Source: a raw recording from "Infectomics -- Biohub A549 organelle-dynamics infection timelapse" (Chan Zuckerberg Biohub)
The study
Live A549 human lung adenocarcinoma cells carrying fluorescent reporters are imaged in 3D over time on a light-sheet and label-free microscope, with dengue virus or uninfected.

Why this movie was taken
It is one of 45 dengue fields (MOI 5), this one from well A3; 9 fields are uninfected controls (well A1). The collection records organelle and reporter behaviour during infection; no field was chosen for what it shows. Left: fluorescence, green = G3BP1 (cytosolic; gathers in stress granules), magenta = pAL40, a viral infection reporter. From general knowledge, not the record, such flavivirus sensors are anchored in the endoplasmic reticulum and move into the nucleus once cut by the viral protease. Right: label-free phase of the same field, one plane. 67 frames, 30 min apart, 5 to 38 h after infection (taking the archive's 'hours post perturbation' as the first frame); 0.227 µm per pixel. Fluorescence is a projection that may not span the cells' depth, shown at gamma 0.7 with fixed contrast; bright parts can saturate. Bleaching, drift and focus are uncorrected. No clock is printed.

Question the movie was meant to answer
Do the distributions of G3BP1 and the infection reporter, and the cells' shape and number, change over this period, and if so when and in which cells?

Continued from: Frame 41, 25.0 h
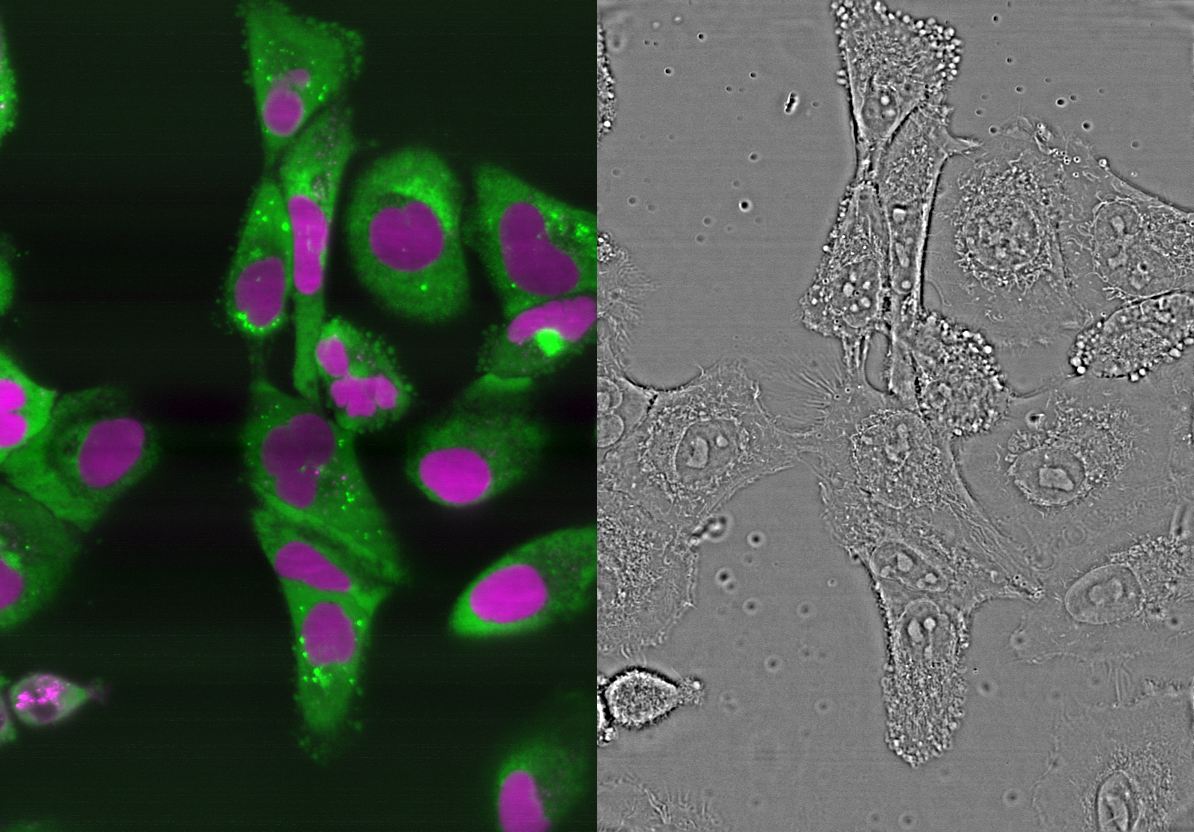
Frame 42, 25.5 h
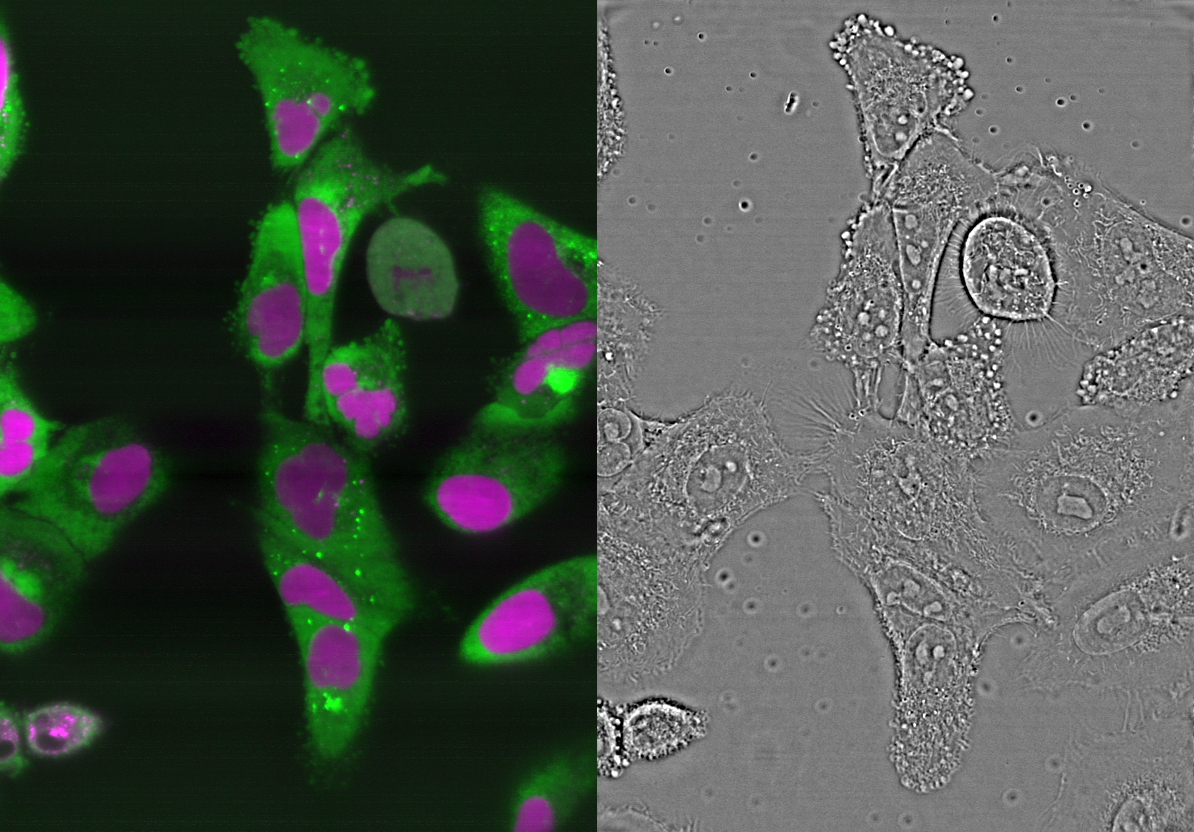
The large cell between the elongated cell's daughters and the upper-right cell has entered mitosis, so neither its own nuclear reporter nor the G3BP1 responses around it have stopped the cycle. It was spread with an intact, pAL40-filled nucleus at 25.0 h. By 25.5 h it is round on dense retraction fibres, with pAL40 dispersed and a broken dark band that is probably chromosomes congressing at the plate. Its single G3BP1 focus is no longer visible, as expected if granules disassemble in mitosis, although height could hide it.

G3BP1 assembly keeps cycling elsewhere. The inner daughter's bright foci below its nucleus have nearly all dissolved while its diffuse cytosolic signal rose, a second cell with clear dissolution. Its outer sister has small foci again. The first responder keeps a few scattered foci, so its pulse has not fully ended. The lone cell's upper daughter now has small foci around its nucleus, and the lower one has gathered foci below its own.

The compact juxtanuclear mass persists unchanged, favouring a slower, less reversible deposit. Its cell's nucleus is now clearly multilobed but retains pAL40, like its presumed sister's, and neither has lysed.

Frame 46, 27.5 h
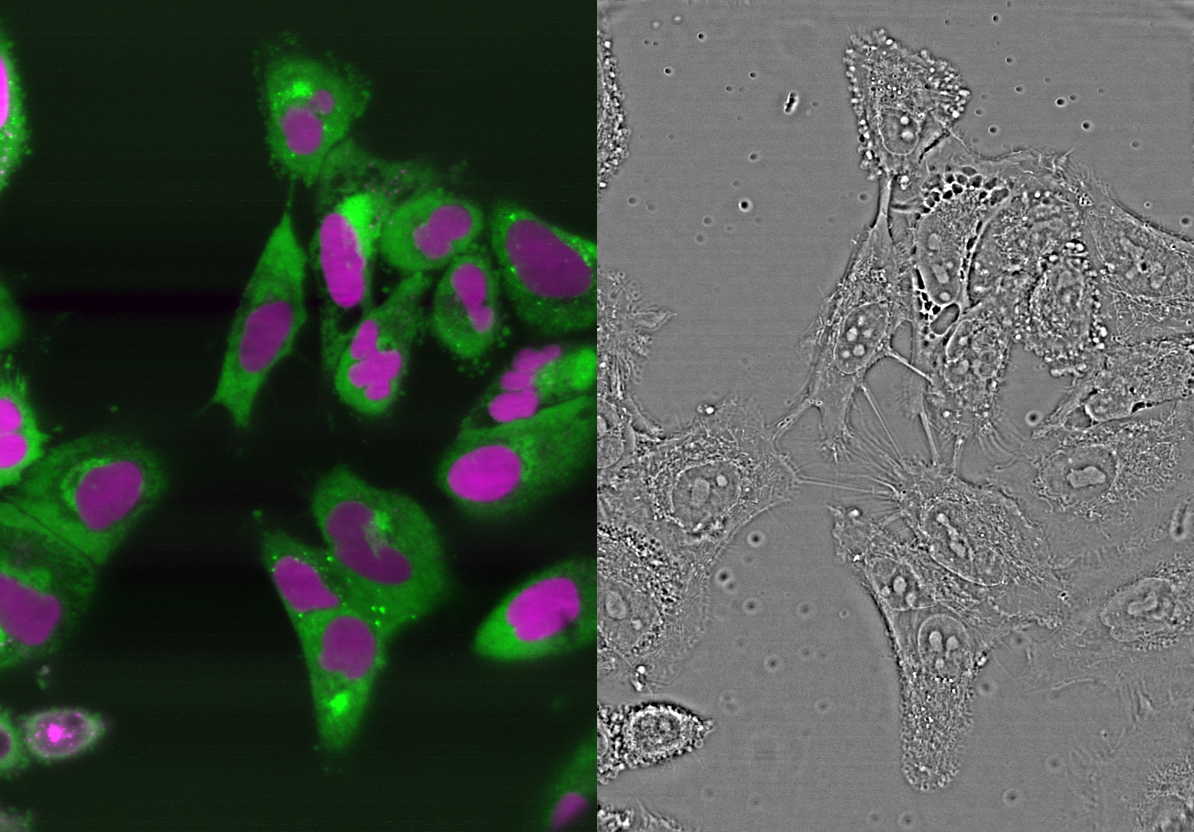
The mitotic cell has divided, and its daughters join the cells with misshapen nuclei. It stayed round through 26.5 h and was two cells by 27.0 h. By 27.5 h both were respreading, the lower one blebbing, with pAL40 back in one indented nucleus and one nearly pinched in two. Normal re-forming nuclei can be briefly irregular, so only persistence would indicate faulty segregation or envelope assembly.

The bright-nucleus cell beside them, formerly the small punctate cell, filled with clear vacuoles by 26.5 h, and they exclude G3BP1, so they are real compartments. Swollen endosomes or macropinosomes, or dilated ER, could explain them; Zika causes ER-derived vacuoles in other work [PMC6971992]. G3BP1 concentrated beside its nucleus may partly be cytoplasm they displaced.

The compact juxtanuclear mass loosened after 26.0 h as its cell lost blebs, so my reading of a less reversible deposit now looks weaker. The first responder's scattered foci have mostly cleared, leaving a patch in its nuclear notch, and the outer daughter has again gathered a bright G3BP1 patch above its nucleus. The lone cell's lower daughter has a dense clump, probably merged foci.

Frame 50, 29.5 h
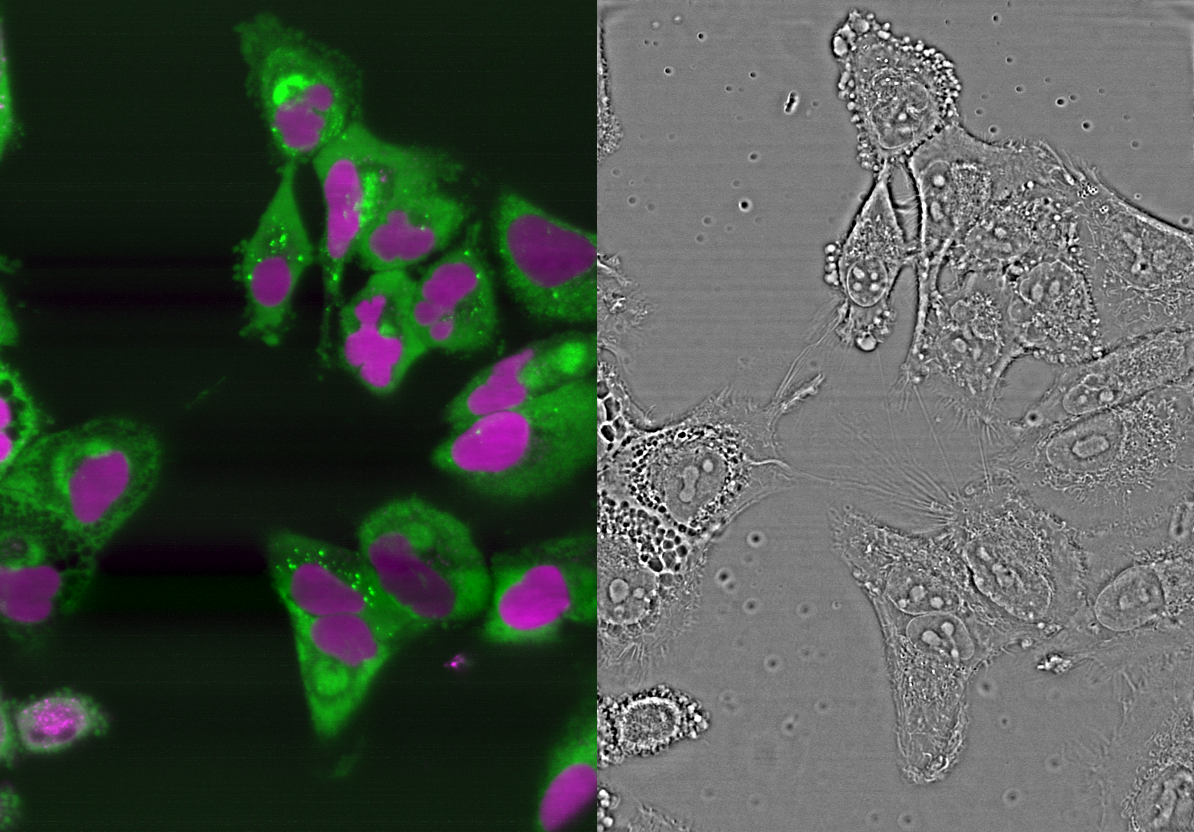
The inner daughter has re-formed G3BP1 condensates after clearing them by 25.5 h, so it now shows repeated reversible assembly like its outer sister. It stayed smooth through 28.5 h, then gained foci at 29.0 h that were brighter and clustered by 29.5 h as it retracted and blebbed. Discrete foci are hard to explain by thickening alone, though contraction and granule assembly may share a trigger. Its outer sister held one compact crescent of G3BP1 above its nucleus throughout, so the two sisters remain out of step. The lone cell's upper daughter gained more foci, while its lower sister's clump diffused into a rounded patch.

Vacuolation, too, comes and goes. The bright-nucleus, formerly punctate cell had lost most vacuoles by 28.5 h, but its G3BP1 patch outlasted them before thinning at 29.5 h; displaced cytoplasm therefore explains little of it. Meanwhile the adjoining left-hand cells filled with G3BP1-excluding vacuoles, one from 28.0 h and its neighbour by 29.5 h. Such rapid clearance favours swollen endosomes or macropinosomes, though reversible ER dilation remains possible.

The newest daughters' nuclei remain misshapen, one now multilobed, making a division or envelope defect likelier. Both showed small foci, and nuclear pAL40 persists.

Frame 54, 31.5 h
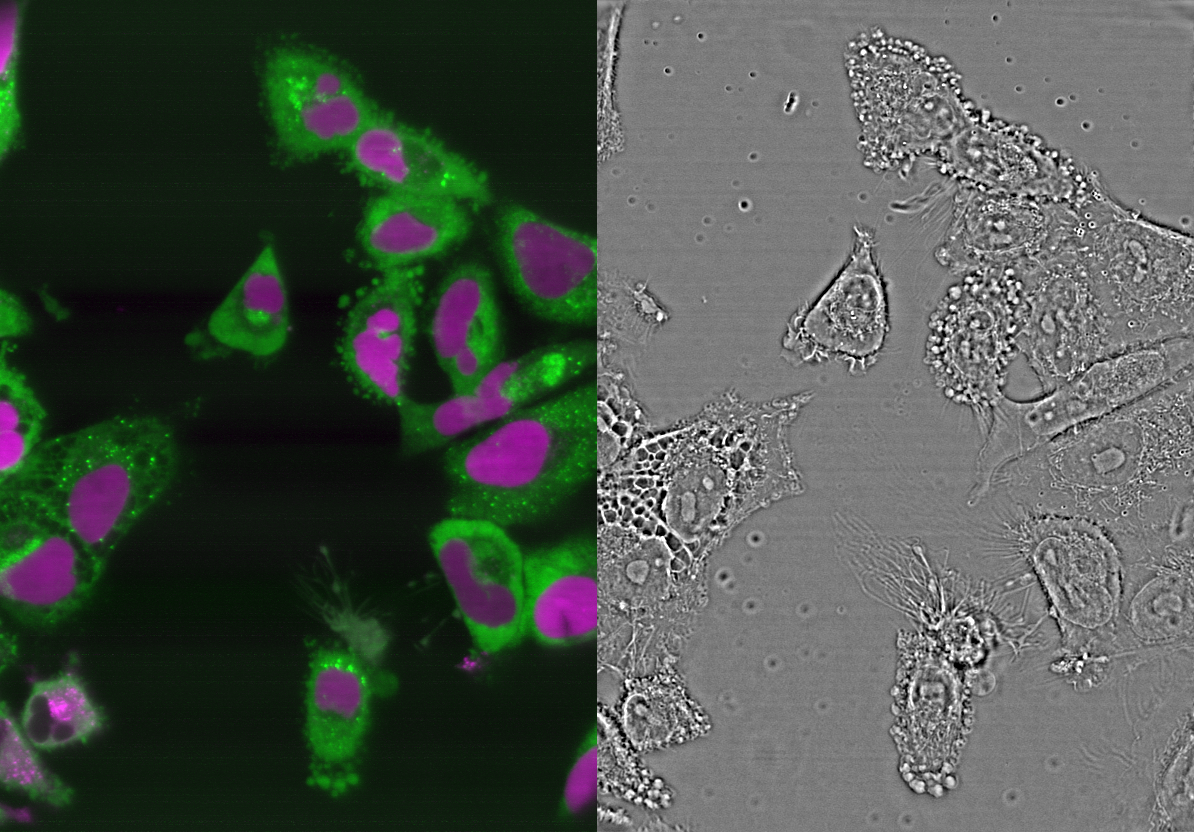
One of the lone cell's two daughters has probably died, the first likely lysis in this field. Both were spread and intact at 30.0 h. By 30.5 h only one nucleus remained beside a refractile mass, and by 31.5 h a granular remnant with weak G3BP1 and no nuclear pAL40 sat among retraction fibres. Rapid loss of soluble contents fits membrane rupture, but the frames cannot separate virus-induced death from other causes. The survivor still has the rounded G3BP1 patch below its nucleus that marked the lower daughter, so the upper, foci-bearing daughter was lost. The survivor blebs and has foci above its nucleus, and the neighbouring first responder contracted away.

G3BP1 assembly remains reversible elsewhere. The inner daughter's foci dwindled after 30.0 h to a perinuclear patch, as it lost most of its blebs and broke from its outer sister, whose own crescent broke up into small foci at 30.0 h. Meanwhile many small foci appeared in the vacuolated left-hand cell and, at 31.5 h, in the left one of the original paired cells, now large with a bright nucleus. Foci alone therefore do not predict death.

The multilobed inward daughter born at 19.5 h has blebbed since 30.0 h but retains nuclear pAL40, so it has not lysed.

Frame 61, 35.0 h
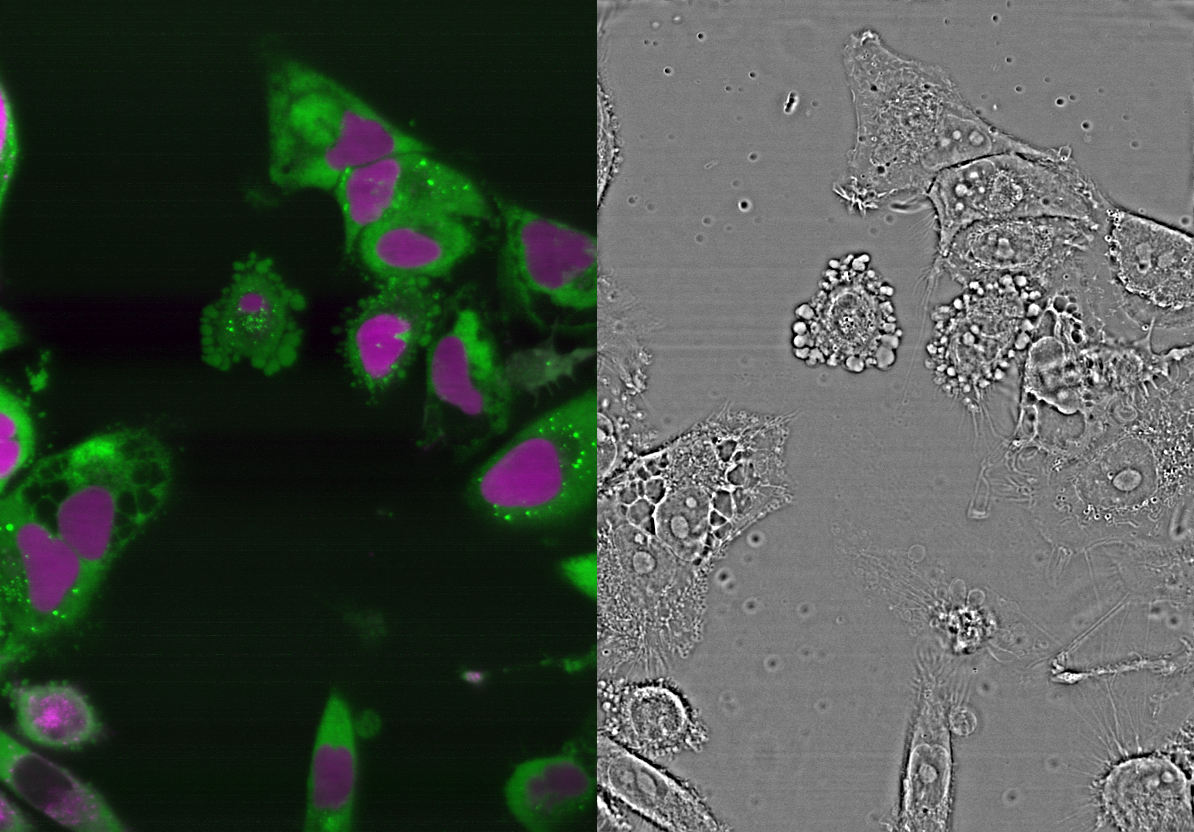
A second cell has probably lysed, while others with the same foci or blebs recovered. The outward daughter born at 19.5 h, elongated with a two-part nucleus and the juxtanuclear G3BP1 patch it has carried since 24 h, still held nuclear pAL40 at 33.5 h, though its patch had shrunk. By 34.0 h it had lost nuclear pAL40 and most G3BP1, leaving spiky remnants. Such rapid loss of soluble contents fits membrane rupture, with no obvious blebbing just beforehand; virus-induced death is possible but unproven.

The survivor of the lone cell's daughters did the opposite. Nearly all its blebs were gone by 32.0 h and its foci dwindled soon after, and it then elongated, again showing reversibility. The uppermost cells also respread by 34.5 h.

The isolated inner daughter rounded and blebbed from 32.0 h, regaining foci by 34.0 h while nuclear pAL40 faded to a small patch. Nuclear damage or compaction is possible, but rounding may lift the nucleus beyond the projection; retained G3BP1 argues against lysis. The left paired cell's foci became fewer and larger, consistent with fusion. The left-hand cell's vacuoles persist, making brief macropinocytosis less likely there. Two small cells at the lower left, one the likely product of the dark-nucleus division, still exclude pAL40 from their nuclei and have no clear G3BP1 foci.

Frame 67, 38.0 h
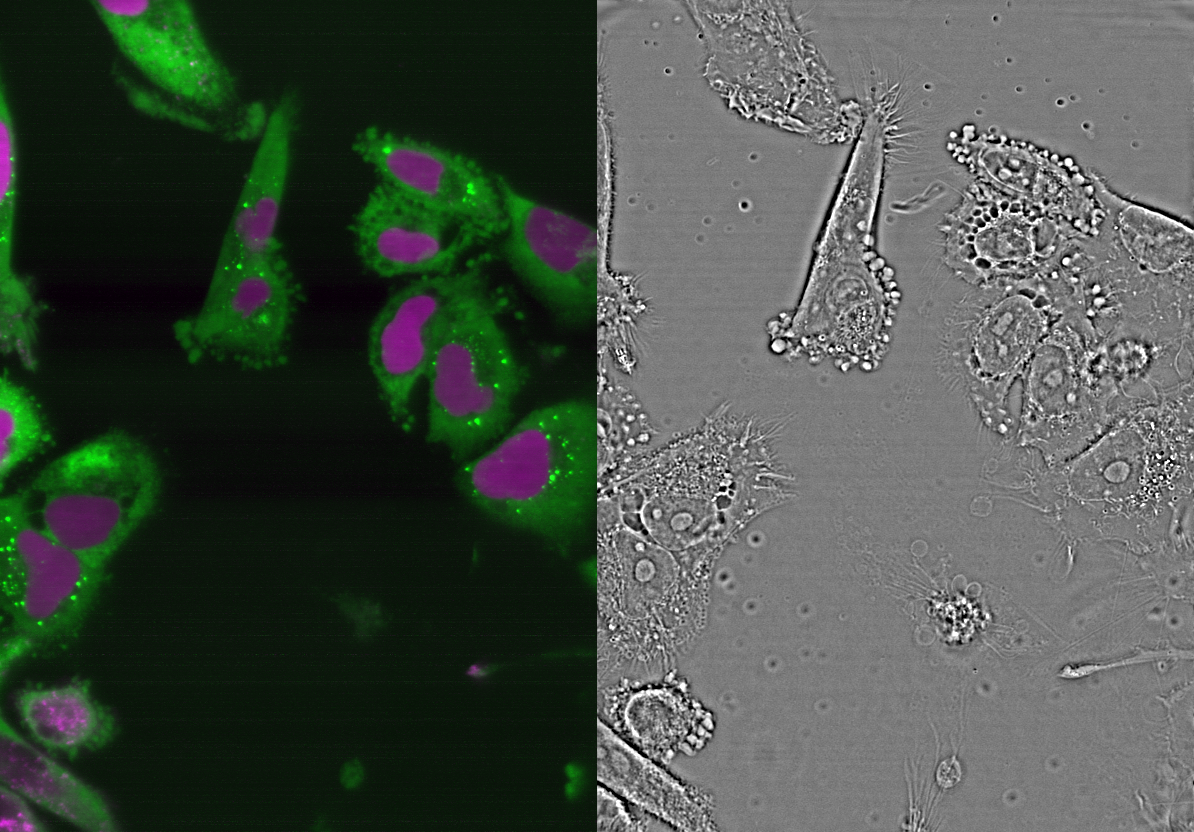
The cells still alter G3BP1 assembly and shape reversibly, with no new division and no clear lysis in full view. A cell at the left edge collapsed into spiky, G3BP1-poor leaflets from 36.5 h, which could be rounding or a further death. The isolated inner daughter's nuclear pAL40 regained much of its area by 36.5 h, so its earlier shrinkage was probably rounding or height rather than nuclear loss. The uppermost cell broke from its neighbours by 37.0 h and extended onto it. That cell's vacuoles, prominent at 36.0 h, cleared as discrete foci appeared. The two cells it left then contracted and blebbed, while the multilobed inward daughter below lost most of its blebs, consistent with changing adhesion and cortical tension.

In the lobed-nucleus cell beside the lysed remnant, a diffuse G3BP1 patch gave way to scattered foci by 37.0 h, suggesting condensation and redistribution. The left-hand cell's vacuoles have largely shrunk, so even long-lived swelling is reversible.

Nuclear pAL40 persists with or without foci, though in the left paired cell it is about half its level at 22 h, through bleaching, turnover or reduced synthesis. The two small dark-nucleus cells have neither nuclear reporter nor clear foci. In uninfected fields of this experiment, nuclei likewise do not fill with pAL40 and G3BP1 stays diffuse over the same hours. Dengue infection is therefore the likeliest origin of both changes, though no viral RNA or protein was imaged here.

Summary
A549 cells carry G3BP1, which condenses when translation stalls, and pAL40, which probably enters the nucleus once viral protease cuts it. At 5 h, G3BP1 was smooth and pAL40 lay in perinuclear puncta beside dark nuclei. Nuclear pAL40 began to exceed the perinuclear signal in some cells at about 8.5 h, was strong in them by 11.5 h, and filled most nuclei by 18 h; it later dimmed, to about half its 22 h level in one well-followed cell. It dispersed in mitosis and returned in daughters, so reporter entry did not block division. Six mothers divided in view between about 11.5 and 27 h, and two more probably did at the field's edges (12 and 24–25 h). G3BP1 foci first appeared at 14.5 h in one cell, then asynchronously in others. Several cells, including the first responder, dissolved and re-formed them, fitting stress granules better than permanent aggregates, although some large juxtanuclear patches remain ambiguous. Blebbing and vacuolation increased from the mid-20s and often reversed. Two cells probably lysed, at 30.0–30.5 h and 33.5–34.0 h. By 38 h the field was sparser, partly because cells moved out of view; most remaining cells had nuclear pAL40 and many had G3BP1 foci.

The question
Largely answered for the distributions. Nuclear pAL40 is absent or faint at 5.0 h, mixed among cells at 12.5 h and widespread at 18.0 h. The exception is a small punctate cell at the left edge, its probable daughter and a similar neighbour, whose nuclei stay dark to 38 h. G3BP1 is granule-free at 12.5 h, focal in two cells at 18.0 h, and focal in many at 25.5 and 38.0 h. Foci appear in cells with nuclear pAL40 and not clearly in the dark-nucleus cells, but they do not scale with its brightness. In the three uninfected fields examined, nuclei did not fill with pAL40 and I saw no comparable compact G3BP1 foci, whereas another infected well repeated both changes. Reporter entry and foci are therefore probably due to infection, not to imaging or time in culture. The onset also matches a similar dengue sensor, at about 8 h [PMC9640912]. Cells also divide, bleb, vacuolate and sometimes lyse, but those events were not counted in the controls, and net cell number is uncertain because cells cross the edges.

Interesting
1. G3BP1 assembly pulses, out of step even between sisters (14.5–38 h). Translation may stall and recover cell by cell, as in hepatitis C virus infection. Flaviviruses usually suppress stress granules [PMC8857493], so leakage past that block is notable. The smallest foci could instead be RNase L-dependent bodies, which dsRNA induces in A549 cells [PMC7008361]. Confident in reversibility and in the difference from controls, not in mechanism. Image every few minutes with a translation reporter and viral RNA label, with and without PKR or RNase L.

2. Daughters born at 19.5 and 27 h kept lobed or multipart nuclei that retained pAL40. Missegregation or faulty envelope re-formation is possible, but the mother of the first pair already had an indented nucleus at 5 h, and multilobed nuclei also occur in an uninfected field, so an infection link is weak. Image chromatin and lamin through mitosis in infected and control cells.

3. Nucleoli are often multiple or irregular at 5 h, whereas several nuclei at 38 h hold one round, prominent nucleolus. This could reflect nucleolar fusion or reduced rRNA transcription. Low confidence: phase shows one plane and few cells, and nucleoli were not counted in the controls, where elongated or multiple ones were still present at 38 h. Test with 3D nucleolar markers and nascent-RNA labelling.

